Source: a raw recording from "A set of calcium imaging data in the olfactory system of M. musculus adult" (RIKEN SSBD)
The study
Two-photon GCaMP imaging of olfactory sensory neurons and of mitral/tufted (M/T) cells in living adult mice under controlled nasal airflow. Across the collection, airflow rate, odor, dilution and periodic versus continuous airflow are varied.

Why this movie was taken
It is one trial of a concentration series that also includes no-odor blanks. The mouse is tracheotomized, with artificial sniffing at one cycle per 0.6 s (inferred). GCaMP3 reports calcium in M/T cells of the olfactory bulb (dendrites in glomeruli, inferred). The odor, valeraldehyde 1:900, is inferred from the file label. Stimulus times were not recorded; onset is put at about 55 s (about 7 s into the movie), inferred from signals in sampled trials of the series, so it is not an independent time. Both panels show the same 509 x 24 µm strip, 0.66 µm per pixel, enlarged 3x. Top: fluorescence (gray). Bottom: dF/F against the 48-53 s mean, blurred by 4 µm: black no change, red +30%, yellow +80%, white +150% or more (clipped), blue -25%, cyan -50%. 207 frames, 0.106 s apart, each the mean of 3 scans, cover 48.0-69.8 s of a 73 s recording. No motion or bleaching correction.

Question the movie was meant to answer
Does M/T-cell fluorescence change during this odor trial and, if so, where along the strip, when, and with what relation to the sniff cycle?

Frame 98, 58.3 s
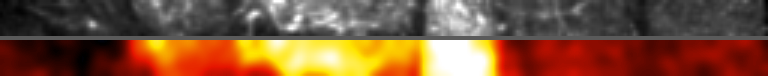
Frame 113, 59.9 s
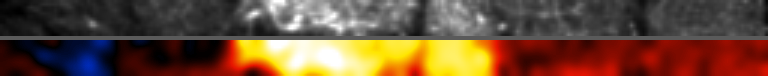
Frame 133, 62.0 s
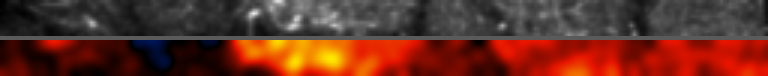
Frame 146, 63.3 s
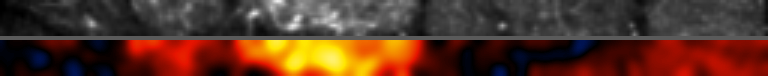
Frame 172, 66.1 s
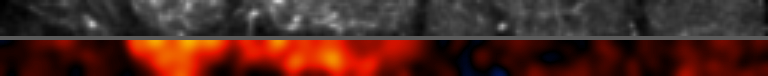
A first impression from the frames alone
One glomerulus responds, falls silent while others stay active, then builds a second sniff-locked response. Frames and notes: M/T dendrites here exceed +100%, return near baseline by about 59.9 s, stay there until about 62.5 s, then climb sniff by sniff to about +58% at 65.2 s before waning. The middle neuropil declines slowly over the same period, so a common brightness or focus change does not explain the regrowth. Off and rebound responses are known in the bulb. Growth over about five sniffs would be unusual for a simple rebound. Inference: slow release from inhibition, recovery of adapted sensory drive, or a changing residual odor concentration passing back through this receptor's effective range (for example, leaving depolarization block of sensory neurons as odor washes out).

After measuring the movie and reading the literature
A glomerulus goes silent, then re-fires after odor
In one trial in one mouse smelling valeraldehyde, the first of three strongly responding glomeruli (odor-processing modules of the olfactory bulb) fell silent, apparently while odor was still on, then became active again in step with the artificial sniffs about 1.2-1.8 seconds after the odor apparently ended, much as already published for another strong odor.

Limits first. This is one glomerulus of three strong responders, in one odor trial, with one blank. Repeats, other dilutions, valve times and sensory-terminal imaging were not available, so the time course is seen and its cause is not tested.

The observation is real. Glomerulus 1 (G1) responds first, at 55.2 s, two to three frames before the other two. Its M/T dendrites exceed +130%, fall to within a few percent of baseline by 60 s, and stay there until 62.5 s. Then sniff by sniff the peaks are 11, 34, 48, 54, 59, 59%, waning to 24% by 69.5 s. Meanwhile the middle neuropil declines and the third glomerulus drops and stays at or below 8%. The second phase lights the same processes as the first (r = 0.88-0.91), mean image shift is about 0.4 pixel or less, and the blank has no such rise. Averaging, clipping or excerpting could not create it.

When did the odor end? In the no-odor blank, the end territory's two steepest rises are at 55.1 and 61.65 s; in the odor trial the other two glomeruli fall most steeply at 61.3-61.7 s. If these mark the valve, G1 fell silent during odor and resumed 1.2-1.8 s after it. The same mark in the odor trial's own end territory is weak.

During silence G1 is unusually still: ripple and variability are below all 11 reference windows, while five other regions keep their ripple. Shorter blank windows can have as little ripple, so this is suggestive.

The sequence is already published for other odors. PMC11633753 found that the earliest-activating glomerulus adapts almost completely to strong ethyl tiglate and rebounds, later for stronger stimuli; rapid adaptation also appears in sensory terminals and survives blockade of feedback inhibition, and a model attributes shutdown and rebound to depolarization block. So the first reader's suggestion of block relieved as odor washes out is the best-supported reading, about 60%. Against it, G1 shows no undershoot, and keeps a large, leading first response, unlike strong stimuli in that paper. Release from inhibition remains open (about 28%): a neighbour shuts down and two territories decline just before or as G1 regrows, and such suppression is documented.

Growth over several sniffs needs no special rebound if many sensory neurons recover at different moments while odor lingers; this is inference.

The source paper was not readable. What may be new is narrow: valeraldehyde as a case, sniff-resolved regrowth, and stillness during silence, each seen once.

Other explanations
1. Postsynaptic inhibition of G1 M/T cells by neighbours, with slow release: about 28%. For: lateral suppression of M/T cells is shown in PMC12236928; OFF responses in M/T glomeruli are reported in PMC13066794; G3 shuts down at about 61.6 s and the branching and right territories decline from 62-63 s, just before or as G1 regrows. It could also flatten the ripple. Against: G2 is still at 61 to 44% in cycle means while G1 regrows; no undershoot; PMC11633753 argued against bulbar inhibition for a similar sequence with another odor. Not excluded here.
2. Adaptation of transduction, then re-excitation by residual odor: about 9%. For: G2 stays sniff-locked to the end of the movie, so odor may linger. Against: does not readily explain a second rise or the flattened fluctuation.
3. Second odor release or contamination: about 2%. For: G3 has a faint late bump (to 8% in cycle means). Against: G2 has no matching rise. Valve times unrecorded.
4. Motion, focus, bleaching, averaging or display artefact: under 1%. The strip is a fixed 24 um section and each frame is a mean of 3 scans (about 5.7 frames per sniff). Averaging can blunt sniff peaks but cannot make a multi-second rise in one glomerulus. Clipping affects only the first peak. Inverting the colour panel is approximate, but the gray panel agrees. The excerpt cuts the start and end, so full recovery is not seen.

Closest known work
- PMC11633753 (opened), nearest. Same: two-photon GCaMP of M/T glomeruli in anesthetized mice; the earliest-activating glomerulus adapts almost completely to strong odor and rebounds (1.35 +- 0.28 dF/F, N = 9) with a delay that grows with concentration; sensory-terminal imaging and a model support depolarization block. Different: ethyl tiglate and hexyl acetate, GCaMP6f, 3 s or 60 s stimuli. In the passages read, no sniff-by-sniff growth, sniff phase or flattened fluctuation.
- PMC13066794 (passages). Post-odor OFF and rebound activity in M/T glomeruli; population code, other odors, mechanism open.
- PMC11908152 (passages). Most sensitive M/T glomeruli respond less at high concentration; attributed to inhibition; no post-offset phase in the passages read.
- PMC12236928 (passages). Lateral suppression of M/T cells within a sniff.
- PMC6397952 (passages). Some M/T cells prefer concentration decrements; spiking, one-sniff timescale.
- PMC8059884 (passages). Diverse and biphasic glutamate input; no silent-then-rebound sequence in the passages read.
- PMC4585128 (not opened; abstract). Habituation attributed to reduced peripheral input.
- PMC9757753, depolarization block in Drosophila larvae (not available).
Left as possibly new: valeraldehyde as another case, sniff-resolved regrowth, and flattened fluctuation during silence, each seen once.

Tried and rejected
- Common brightness, focus or motion change: rejected.
- Late rise in the blank: absent.
- A different process drifting into view: rejected, r = 0.88-0.91.
- Undershoot below baseline: not found, which weakens the link to PMC11633753 and to inhibition alike.
- Progressive phase lag in the second phase: not found, -46 to -42 deg.
- Ripple loss as chance: unlikely for 25-frame windows (0 of 11), but 12-frame blank windows can be as low (0.0013).
- End-territory ripple in silence (0.0542) is 4% below its lowest pre-odor window (0.0565): trivial beside G1's loss of about 97% from its median.
- Earlier sniff phase (74 deg at 56.9-58.7 s) differs from the late one but lies on a steep, partly clipped decay; not interpreted.

